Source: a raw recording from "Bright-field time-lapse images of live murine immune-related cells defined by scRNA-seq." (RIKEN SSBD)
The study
Single live mouse cells were filmed, then isolated by an automated cell picker and profiled by single-cell RNA sequencing, which gave each cell its type. One set covers three cell lines (T cell, leukemia, hematopoietic progenitor); the other covers primary CD4+ T, CD8+ T and B cells from blood.

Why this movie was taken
It is one of many single-cell recordings pairing label-free images with a sequencing-based identity. This cell was assigned to the T cell line; the three lines were apparently imaged as a mixture (inferred from the file name). Greyscale bright field, Nikon Ti2-E, 20x objective, one focal plane; brightness is optical contrast and depends on focus, not a reporter. 30 frames, 1 min apart, 0 to 29 min. No treatment, stimulus or control is recorded; medium, temperature and substrate are unknown. The field is a 32 x 32 µm crop, enlarged 4x from 100 x 100 px (0.08 µm per pixel as shown), with fixed contrast and no averaging. The crop appears to be re-centred on the cell in each frame, so travel cannot be read and other objects may shift because the crop moves. Nothing was chosen for an event.

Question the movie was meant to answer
What do the outline, size and internal texture of this live cell look like over about half an hour, and do they change?

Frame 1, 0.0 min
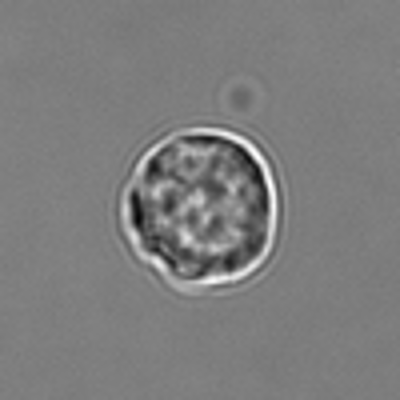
This is a single mouse T cell-line lymphocyte, an identity that comes from sequencing it after filming rather than from its appearance. In lymphoid lines, a large nucleus typically fills most of the cell, leaving a thin rim of cytoplasm with mitochondria and vesicles. Under the plasma membrane, an actin-myosin cortex holds the cell round by balancing tension against internal pressure. Where the cortex weakens or detaches, the membrane can bulge as a bleb; where actin polymerises, it can push out a protrusion or ruffle. Either can remodel the edge within a minute, so one-minute sampling will catch slow shape changes but may miss single blebs. With no stimulus recorded, the movie probes the cell's baseline behaviour.

The cell now appears intact and probably alive: it is about 12 µm across, with a continuous, refractile boundary and a richly mottled interior. Most of its surface is smoothly curved, as expected for a tense cortex with little spreading. One side differs, carrying a shallow bulge and a neighbouring indentation with folded contrast beneath it, so the cortex is probably locally uneven there, through a low bleb, a ruffle or a membrane fold. The mottling mixes chromatin and organelles, and no nuclear boundary can be assigned confidently. Nothing suggests a cleavage furrow, and a single frame cannot show whether the bulge is growing or retracting.

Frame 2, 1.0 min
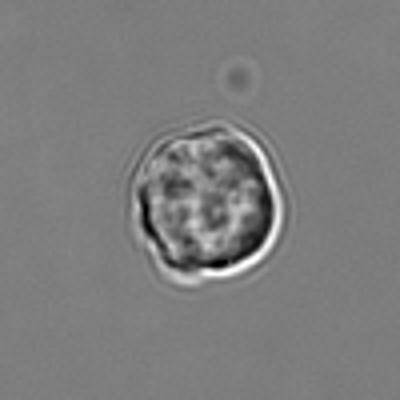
The T cell is remodelling its surface within a minute while keeping nearly the same overall size, so its cortex is active rather than passively round. The smooth arc across from the earlier bulge has become a flattened shoulder ending in a blunt corner, while the bulge and notch have softened into a straighter, shallowly concave edge with a faint lobe beside it. Probably, actin-myosin tension rose in some stretches and eased in others, letting internal pressure push the membrane out where the cortex gave way. Actin-driven ruffling would look similar here.

The interior mottling is also rearranged, and few features can be matched with confidence. Organelles may have been carried along by the deforming cytoplasm, or the loosely held cell may have rolled. The boundary has become fainter along the flattened side, which could mean a thinner edge there, but a tilt or focus shift would do the same. The cell has not set up a clear front and rear.

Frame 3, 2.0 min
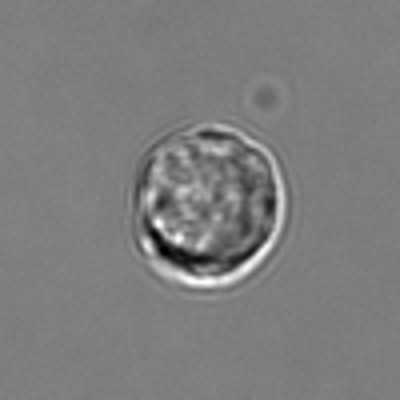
The T cell has rounded up again within a minute, so the flattening and indentation it showed were reversible and did not lead to a stable front or rear. The concave edge has filled out into a continuous convex arc, and the blunt corner has relaxed into a low swelling over a dark crescent, with a slight dip beside it. Overall diameter is still close to 12 µm, which argues against marked swelling or shrinkage. Probably the actin-myosin cortex evened out its tension at the old indentation while a small bleb or ruffle persisted at the swelling, though rolling could have turned a different profile into view.

The interior now looks finer-grained, with bright granules, perhaps vesicles or mitochondria, lining the inner side of a thick dark band where the edge filled out. A curved contrast border opposite may be the nuclear margin beside a cytoplasmic rim. A focus change could also account for much of this new texture.

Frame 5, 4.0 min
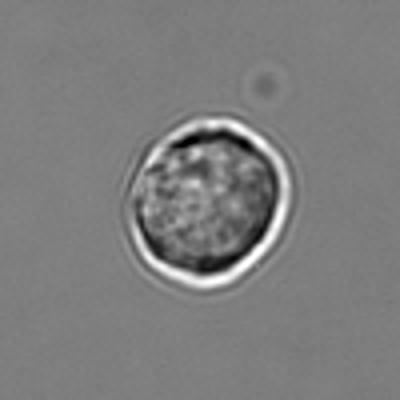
The T cell keeps cycling through short-lived cortical deformations without settling into a polarised shape. By 3 min it had pushed out a blunt corner near the earlier swelling, with a flattened edge beside it and a step in the outline on the far side of that edge. A minute later the corner and step have smoothed into a slightly oval, faintly angular outline. Turnover within a minute suits actin-myosin tension shifting from patch to patch, with internal pressure filling the slack regions; rolling could contribute.

The bright granules that lined the dark band at 2 min are no longer distinct, and the interior is more evenly fine-grained, so my vesicle or mitochondria reading is weakened, as is the possible nuclear margin. The cell looks marginally larger, but its boundary is also thicker and brighter, so swelling cannot be concluded. A nearby out-of-focus particle keeps its blur, making general focus drift less likely than the cell itself tilting, rising or rounding.

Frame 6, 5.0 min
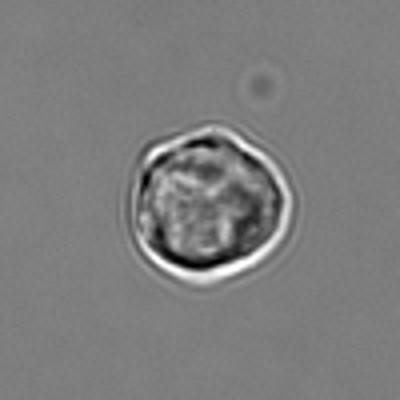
The T cell has redistributed its cortical deformation around the whole edge instead of completing a return to a round shape. The slightly oval outline of 4 min now has several blunt corners. One has sharpened at the earlier swelling, with flat to slightly concave stretches on both sides, and another has formed on the formerly faint, smoothly sloping flank. Probably the actin-myosin cortex pulled some patches inward while neighbouring ones yielded to internal pressure. Having several corners at once fits patchy tension better than one leading protrusion, although small ruffles or a roll could produce a similar profile.

The long axis is about 1 µm shorter, while the width is nearly unchanged. This weakens the hint of swelling at 4 min; tilting or reshaping is more likely than volume loss. The fine-grained interior has become coarser, with a paler central domain partly bordered by a dark band. That border could be a nuclear margin, but its sudden appearance also suits tilt or a changed optical section.

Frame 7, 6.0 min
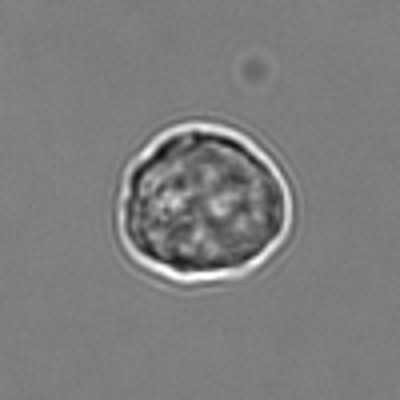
The T cell has relaxed its many-cornered contour into a broader oval, so the patchy deformation at 5 min was another brief state. The sharpest corner has rounded into a low dome and the faint, flat flank has filled outward, leaving a slight dip between them. Across the cell, a shorter flattened stretch persists. Probably cortical tension eased at the corner and flank and internal pressure pushed those regions out, though rolling could present a similar profile.

The long axis has regained about 1 µm and the width across it has grown by about 0.7 µm, so the profile covers roughly 15% more area than a minute earlier. Reshaping within the plane would trade length for width; growth in both suits a cell that has flattened or tilted. Swelling cannot be excluded from one focal plane.

A narrow strand of contrast now lies just beneath the dome; it could be a membrane fold or cortex behind a shallow bleb, but one frame cannot decide. The paler central domain and its dark border have given way to scattered bright patches, which weakens the nuclear-margin reading. The nearby particle's blur is similar, again making a general focus shift unlikely.

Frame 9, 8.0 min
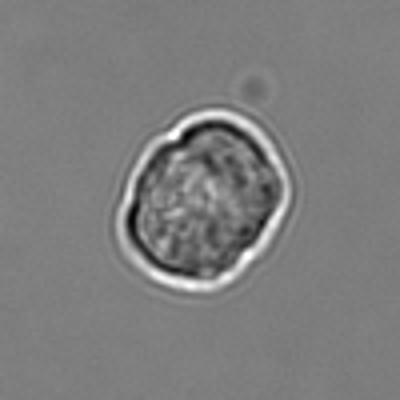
The T cell is shifting from broad, low deformation to deeper, more localised indentation, still without forming a clear front. By 7 min its relaxed oval had crumpled: a small bump with a notch on either side broke the contour beside the dome, and the opposite flank became concave. By 8 min the small bump had merged into a smooth shoulder, leaving one sharp notch next to a broad lobe, while the opposite edge straightened and the long axis swung by about 35°. Probably, cortical actomyosin pinched some patches inward and pressure rounded out their neighbours. The opposite dent moved about 20° in the same sense as the long axis, but the notch did not follow, so a simple in-plane rotation is not enough, though turning or tumbling could contribute.

The notch and opposite flank remain about 11 µm apart, too far to suggest a cleavage furrow. The interior has become finer-grained within a nearly continuous dark inner edge, while the nearby particle's blur is similar. A change in the cell's height or tilt would explain this more readily than a reorganisation of its organelles.

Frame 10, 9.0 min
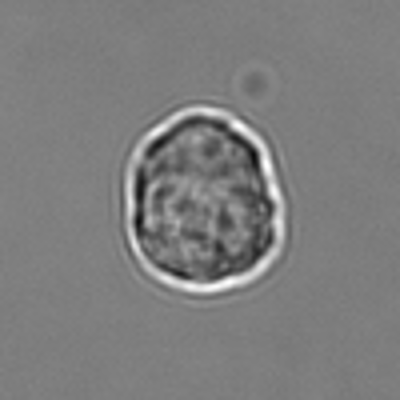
The T cell has probably turned further in the focal plane while releasing the deep indentation of 8 min. Its long axis has swung by another 45° or so in the same sense as between 7 and 8 min, and the low stretches on both flanks have shifted by a similar amount. Where the sharp notch lay, the edge is now a nearly straight slope, the opposite straightened flank has filled outward, and the cell has become egg-shaped, with one narrower end. Turning alone would have carried the notch round intact, but it has opened into a shallow stretch, so cortical actomyosin probably relaxed there as well. One tapered outline does not establish a front, and the loss of the notch further weakens any reading of cytokinesis.

A small step has appeared on the flank near the particle, with fine granular and linear contrast just beneath it. This could be a low bleb, ruffle or membrane fold.

The interior is coarser and its dark inner edge thinner and broken. The particle's blur is unchanged, so a tilt or height change of the cell itself explains this better than a shift of focus.

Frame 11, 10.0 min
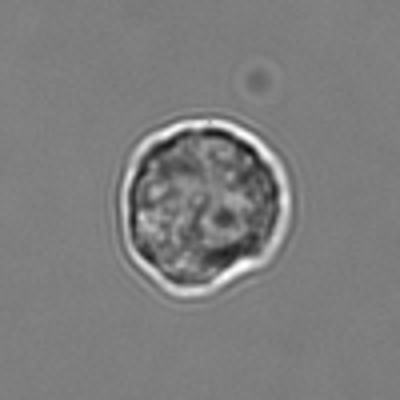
The T cell has lost its egg shape and dented in a new place, so the taper at 9 min was not a lasting polarity. The narrow end has drawn in and rounded while the sides filled outward: the long axis is nearly 1 µm shorter and the width grew by a similar amount, which suits reshaping at roughly constant volume. The small flank step has smoothed into a convex arc, fitting a short-lived bleb or ruffle. At the formerly blunt end, a shallow concavity now separates two rounded shoulders, with a dark patch beneath it. Probably actomyosin pulled this patch inward while tension eased elsewhere, although a roll could have brought an existing dent into view.

Inside, a compact dark spot within a paler zone lies close to a similar, less distinct one at 9 min. It could be a nucleolus or dense chromatin, but the match is tentative. The particle's blur is nearly unchanged, so focus drift explains little here.

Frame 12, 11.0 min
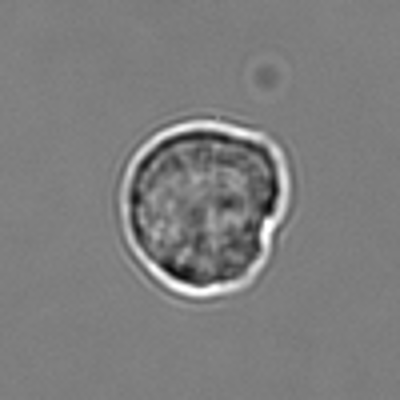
The T cell has probably turned partly in the focal plane, carrying its dent with it, while the cortex pinched that dent tighter. The indentation now lies about 40° further round the edge, toward the particle. The compact dark spot inside moved through a similar angle in the same direction, and a dark patch near the opposite edge may have followed. Independent relaxation and new contraction would not readily shift them together, so some of the "migrating" deformation in earlier notes may have been rotation.

Rotation alone is not enough: the broad concavity has become a narrower, sharper notch, and a blunt shoulder has formed near the particle. Probably actomyosin tension concentrated at the notch while pressure rounded its neighbour.

The dark spot's persistence strengthens the case for a real internal structure, perhaps a nucleolus or dense chromatin. The interior is slightly finer-grained, but the dark rim is no thicker overall and the particle's blur is similar, so little here calls for a change in the cell's height or for a focus shift.

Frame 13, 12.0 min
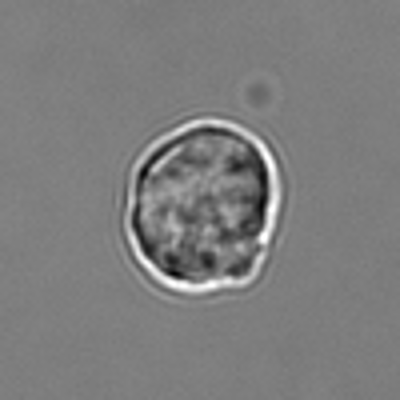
The T cell is loosening the sharp pinch of 11 min while deforming elsewhere, so the tight notch was another brief cortical state. The notch has opened into a shallow kink, and beyond it a blunt lobe is now set off by a second slight concavity. The opposite side has flattened, with a faint dip further along, and the cell is about 1 µm narrower at almost unchanged length. Probably actomyosin tension eased at the notch and rose along the flattened flank, while pressure filled the lobe. A smaller projected area could also mean the cell became taller or tilted.

The kink lies about 15° further from the particle, but the dark patch near the opposite edge barely moved, which favours reshaping over rotation this time. The compact dark spot cannot be matched to any of several new ones, so my case for a lasting nucleolus or chromatin mass is weakened. A thin, straight line beneath the flattened flank could be a membrane fold, though an optical fringe along that edge is also possible.

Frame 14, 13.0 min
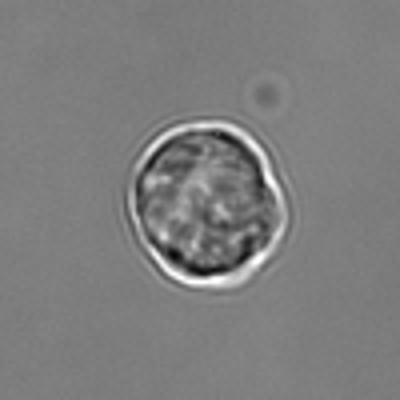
The T cell has probably turned by some 35-40°, carrying its indented flank nearer the particle while its small, pinched lobe spread into a broader bulge. The long axis, the outline as a whole and the interior mottling all shift by about this angle in the same sense, the sense in which the dent moved at 11 min. The kink that flanked the lobe at 12 min is therefore probably the shallow bend that now borders the bulge on its particle side, and the flattened flank opposite has filled out.

Turning does not explain everything. The two borders of the lobe moved by unequal amounts, so the lobe widened as it was carried round. The dark inner rim is interrupted at the bulge, which is relatively pale with a faint boundary. This suits membrane pushed out by pressure where the cortex is weak, as in a broad bleb, though an actin-driven ruffle remains possible. The cell is nearly 1 µm shorter at unchanged width, so its profile is a little smaller; tilt or added height could do this without volume loss.

The straight line vanished along with the flattening, so it was probably an edge fringe or a transient fold rather than a lasting structure. Just beyond the bulge, a thickened, paler patch of edge could be a thin membrane flap or a tilted surface.

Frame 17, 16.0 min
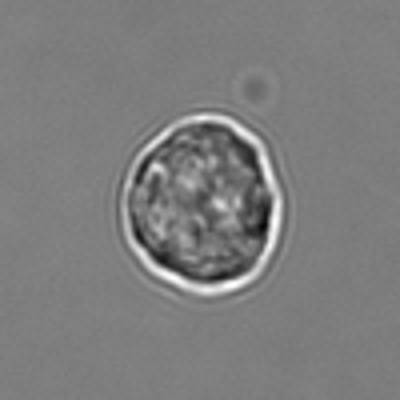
The T cell has withdrawn its broad bulge, but the same flank keeps deforming, so a patch of cortex there may be repeatedly weak. At 14 min the bulge flattened into a nearly straight side while a blunt apex rose at the end toward the particle. At 15 min a small, sharper bump broke out beside a concave stretch on the flank, and the cell widened across until it was almost round. By 16 min only a slight kink remained, with a dark patch beneath it, and the cell had narrowed and elongated again. Local cortical weakening followed by actomyosin recovery would probably explain the bump, although rolling could bring a different bump to this position.

The outline is now about 1 µm longer than at 13 min without becoming narrower. Slight flattening or tilt could enlarge the profile, so swelling cannot be concluded. The thickened, pale edge lasted through 14 min and then disappeared, fitting a temporary flap or tilted surface. Apart from the near-round state at 15 min, the long axis lies within about 15° of its 13 min direction, so the turning has largely paused; neither end has become a lasting front.

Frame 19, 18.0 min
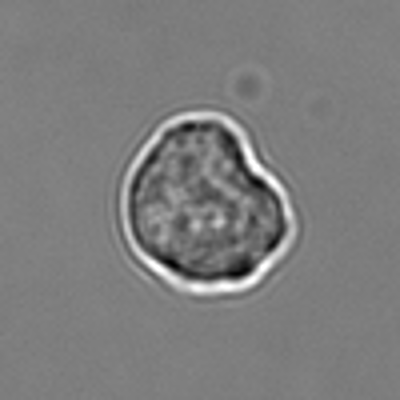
The T cell has pushed a broad lobe out of the repeatedly deforming flank, making its most asymmetric outline so far. At 17 min a sharp notch bit into the edge facing the particle, while the dark patch under the 16 min kink spread into a crescent beneath the neighbouring edge. By 18 min the notch had widened into a deep concavity and the lobe beyond it had advanced about 1 µm. The notch stayed close to the same place, so rotation alone explains this poorly. Probably actomyosin pulled the notch inward while pressure drove cytoplasm into the weaker neighbouring patch.

The crescent has given way to granular texture continuous with the cell body, which suits cytoplasm filling the lobe; an actin-driven protrusion or tilt remains possible. The opposite side stays smoothly convex without a matching furrow, so cytokinesis is not supported. The lobe could be an incipient front, but only persistence would distinguish that from another brief bulge.

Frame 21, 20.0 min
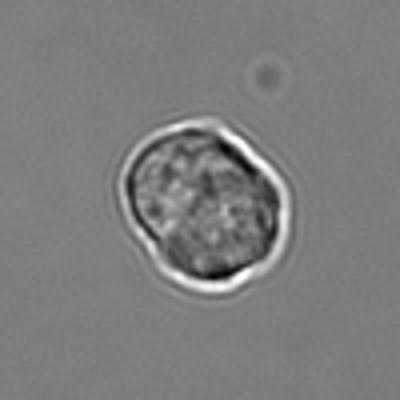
The T cell appears to have thrown out and lost a bleb within two minutes, while its broad lobe drew back instead of becoming a front. At 19 min a pale, thin-edged dome about 4 µm wide rose beside the notch, on the flank facing the particle. A dark, fine-lined arc continued across its base, probably the old actin cortex or a membrane fold left behind as pressure lifted the membrane. This is the movie's strongest evidence for blebbing and strengthens that reading of the pale 13 min bulge, although a ruffle seen edge-on could look similar.

By 20 min the dome has gone and a thick, dark inner band underlies a straightened edge there. Cortical actin and myosin probably reassembled and pulled the membrane in; rolling could also have hidden it. The opposite flank has a new shallow dent beside a smooth grey, granule-poor patch, perhaps another weak region. The two indented sides remain about 10 µm apart, so they do not suggest cytokinesis.

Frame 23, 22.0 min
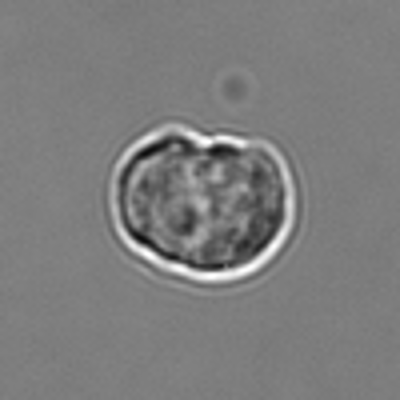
The T cell first smooths its outline while staying oval, then turns and buckles again on the flank facing the particle, so its dented flank remains mobile after losing its bleb. By 21 min the small notch at the far end of the cell has filled out and only a shallow dip interrupts the particle-facing flank, but the cell is clearly elongated, about 14 by 11 µm. By 22 min that dip has become a notch and a neighbouring step between two shoulders, with dark bands beneath. Probably cortical actomyosin tightened here while pressure rounded the shoulders, one of which now rises to a blunt peak.

The whole cell has probably turned by about 10° to 21 min and a further 20-30° to 22 min. The long axis, the dip and the opposite dented flank all moved round in the same sense, and the interior mottling shifted with them by slightly less. The dented flank is therefore being carried with the cell body as well as reshaped.

The smooth grey patch on the opposite flank is gone by 21 min without bulging, which weakens my weak-cortex reading. A dark spot in a paler zone could again be a nucleolus or dense chromatin, but at 21 min it was only a diffuse shadow. The opposite flank is flattened too, but the two sides remain about 10 µm apart, so cytokinesis remains unsupported.

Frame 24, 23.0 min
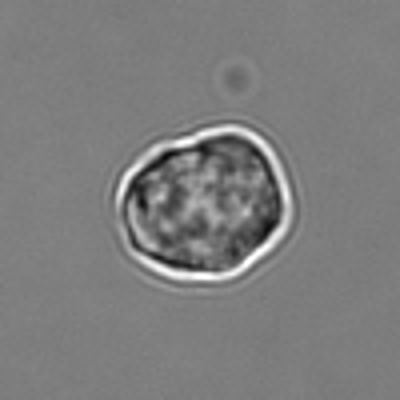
The T cell has resolved its buckled, particle-facing flank by refilling one side, so the notch and step of 22 min were another brief cortical state. The step has disappeared into a broad, smooth dome. Across the shallow remnant of the notch, the former peak has sunk to a blunt corner. Probably tension eased beneath the dome and pressure filled it; its granule-poor interior suits a broad bleb of cytosol, but it lacks the thin edge and basal arc seen at 19 min.

The cell probably also rolled slightly in the focal plane. The peak, notch and shoulder, plus a tentatively matched dark patch near the opposite edge, all shifted about 15-25° the same way.

Rotation does not explain the opposite flank, where a rounded stretch has become straight to slightly concave between two corners, probably through new actomyosin pull. This dent and the notch remain about 10 µm apart, so there is still no cleavage furrow. The dark spot of 22 min has only a vague counterpart, leaving the nucleolus reading unsettled.

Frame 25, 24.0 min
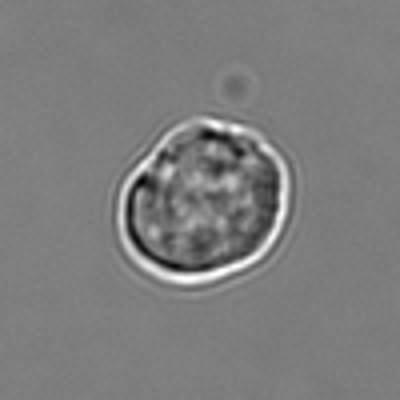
The T cell has probably turned again by about 20-25°, carrying its notch further from the particle while the dome beside it deforms. The outline and the long axis both shift round in the same sense as at 22 and 23 min. On that reading the shallow concavity now lying further from the particle is the old notch, and the swelling near its former place is largely the crest of the 23 min dome brought round, so no fresh bulge at the notch is needed. Interior features do not shift consistently, so the turn rests on the outline alone.

The dome itself has changed. One side of its crest has a thin, faint edge over a grey, granule-poor interior, and two small steps break its formerly smooth contour on the other side, with a dark arc just inside. That arc resembles the one beneath the 19 min bleb, so it may be detached or reforming actin cortex under lifted membrane, although a fold or ruffle could look similar.

The opposite flattened flank has filled outward and its corners have rounded, probably as tension eased, so there is no deepening furrow. The cell is only about 0.4 µm broader at similar length, within what reshaping or tilt would give.

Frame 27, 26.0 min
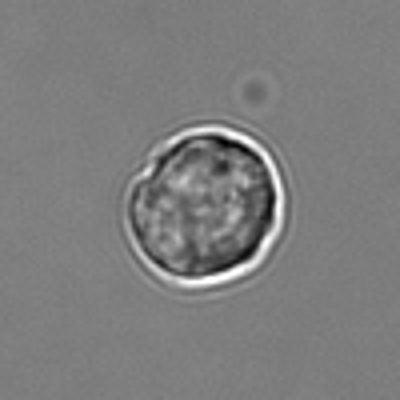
The T cell has drawn its bulge back in and tightened the neighbouring dent into a sharp notch, so this episode again left no lasting front. At 25 min the swelling had become a blunt lobe beside an uneven, beaded stretch of edge about 3 µm long. By 26 min the lobe had sunk into a smooth, broad arc underlain by a dark band, and the beading had condensed into one notch. Probably actomyosin reassembled beneath the lifted membrane and pulled it in, with the beads being folds of slack surface, though small ruffles or blebs could look the same. The dent stayed within about 10° of its 24 min position and the long axis hardly moved, so the turning has paused and this tightening is local pinching.

The opposite flank straightened over a dark patch at 25 min and is now slightly dented. The two dents face each other but lie about 11 µm apart, no closer than before, so they do not suggest cytokinesis. The cell is rounder and nearly 1 µm shorter at similar width; lost bulging or tilt explains this without shrinkage. A compact dark spot sits near the lost lobe, but it has no secure match at 25 min.

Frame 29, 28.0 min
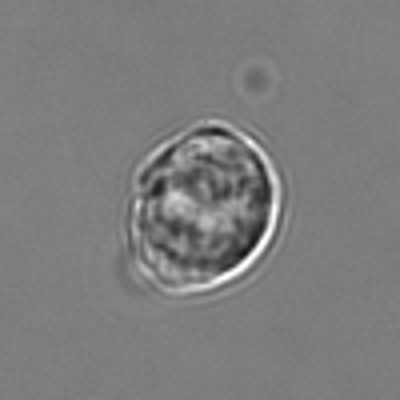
The T cell first tightens its notch and pushes out the neighbouring shoulder, then reverses that within a minute and deforms further round its edge. At 27 min the notch has deepened in place while a lobe rises toward the particle, lengthening the cell by roughly 1 µm, and the opposite dent has filled out. Probably actomyosin pinched the notch and pressure drove cytoplasm into the lobe. Curved dark lines across the lobe could be detached cortex or folds.

By 28 min the lobe has flattened into a nearly straight slope ending at a narrow cleft, with a dark spot just inside, perhaps the old notch shifted by local folding or a slight roll. Beyond the cleft, the edge is thin and doubled, and a granular zone lies outside an internal dark arc. This could be a broad bleb refilled with cytoplasm, a ruffle or overlapping membrane; a faint shadow outside might be an out-of-focus flap. The boundary is fainter round much of the cell while the particle's blur is unchanged, so the cell itself has probably tilted or changed height rather than the focus having shifted. The cell stays elongated, but its changing ends do not establish a front.

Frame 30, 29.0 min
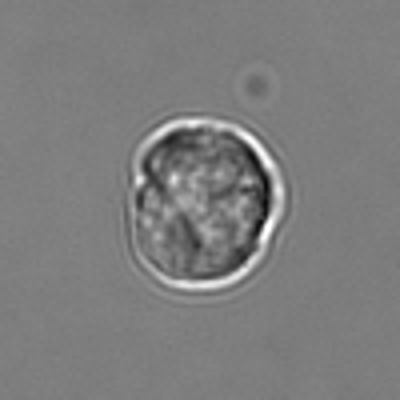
The T cell ends the movie still reshaping, smoothing most of the disturbed flank while keeping the cleft as a small crease. The straight slope beside it has filled into a convex arc, probably as cortical tension eased and internal pressure pushed it out. Beyond the cleft, the doubled edge has become a single smooth boundary and the internal arc and outside shadow have gone. That suits a bleb or flap whose cortex reformed, although tilt could merge overlapping edges.

A dark line now runs inward from the cleft, roughly in line with a streak deeper in the cell. It could be a surface fold or an indented nucleus. The opposite flank has a new low bulge and shallow dent, but the dent lies about 11 µm from the cleft, so no division furrow is evident.

The interior is finer again and the dark rim has only partly recovered from 28 min, so tilt or height may still be changing. Since 17 min the main indentation has moved roughly 120° round the edge, in step with the opposite dented flank since 20 min. A slow turning of the whole cell in the focal plane, with local deformation on top, explains this better than a string of unrelated dents. Over 29 min, the cell has stayed intact and similar in size, with no lasting front. Bright field alone cannot confirm actomyosin as the driver.

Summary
The T cell keeps reshaping its surface while its whole body slowly turns in the focal plane. Its shape probably reflects a balance between tension in an actin-myosin cortex and internal pressure: tense patches dent inward, and slack or detached patches bulge. It starts nearly round at 0 min, with one uneven flank, then alternates between angular and smoother outlines, becoming oval at 6 min. A sharp notch at 8 min opens by 9 min as the long axis swings. A dent forms at 10 min, tightens and moves about 40° round at 11 min, opens beside a lobe at 12 min and is probably carried a further 35-40° by 13 min, when the turning pauses. From 17 min one indented flank, sometimes a deep notch and sometimes a shallow dip, moves about 120° round the cell by 29 min, mostly between 20 and 24 min. The opposite dented flank keeps step from 20 min and the interior mottling tends to shift the same way, so whole-cell turning explains this better than new dents each time. A broad lobe advances at 18 min, and a bleb-like dome appears at 19 min and is gone by 20 min. Depth and sharpness change within one to three minutes, but the dented flank itself persists. The cell stays intact, with no lasting front; the two dented flanks stay 10-11 µm apart, so no furrow deepens. Cortical tension remains inferred, because bright field shows neither actin nor myosin.

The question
Partly answered. The outline clearly changes: nearly round at 0 min, oval at 6 min, lobed at 12 min, notched and elongated at 22 min, and rounder but creased at 29 min. Size changes are modest: about 12 µm across at 0 min, 14.3 by 11.1 µm at 22 min and 13.2 by 11.5 µm at 29 min. The profile is largest around 9-11 and 18-19 min, some 15-20% above its value at 0 min, and falls back near that value at 13 and 26 min. Flattening or tilt would do this, so swelling cannot be established. Texture shifts between coarse and fine mottling without tracking the thickness of the dark rim. The nearby particle's blur stays constant, so general focus drift is unlikely, but tilt and height change remain possible. No nucleus or organelle could be identified securely.

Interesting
1. The cell turns in the focal plane, at roughly 10° per minute on average from 17 to 29 min and with pauses, while staying at nearly the same distance from the particle. This could be passive rotation of a loosely held cell or torque from its own cortex; a deformation travelling round a still cell is less likely, because the interior tends to turn too. Confidence is moderate for turning, low for cause. Surface-bound beads and a nuclear dye in 3D, with and without myosin inhibition, would test it.

2. The cell keeps deforming at one flank that travels with it, from about 17 to 29 min. A patch of cortex that stays weak or contractile would do this. Confidence is low to moderate, because tilt could bring new surface into view. Labelled actin, myosin and ezrin, followed in the cell's own rotating frame, would show whether the patch is the same.

3. The cell raises a pale dome at 19 min over a dark basal arc, and it is gone by 20 min. This suggests membrane lifting off an old cortex and then being retracted; in other cells blebs expand in about 10-30 s and retract over 1-2 min (PMC4632591), so one-minute frames would catch only part of the cycle. Confidence is moderate; a ruffle remains possible. Imaging membrane and actin every second, with myosin or Arp2/3 inhibition, should separate them.

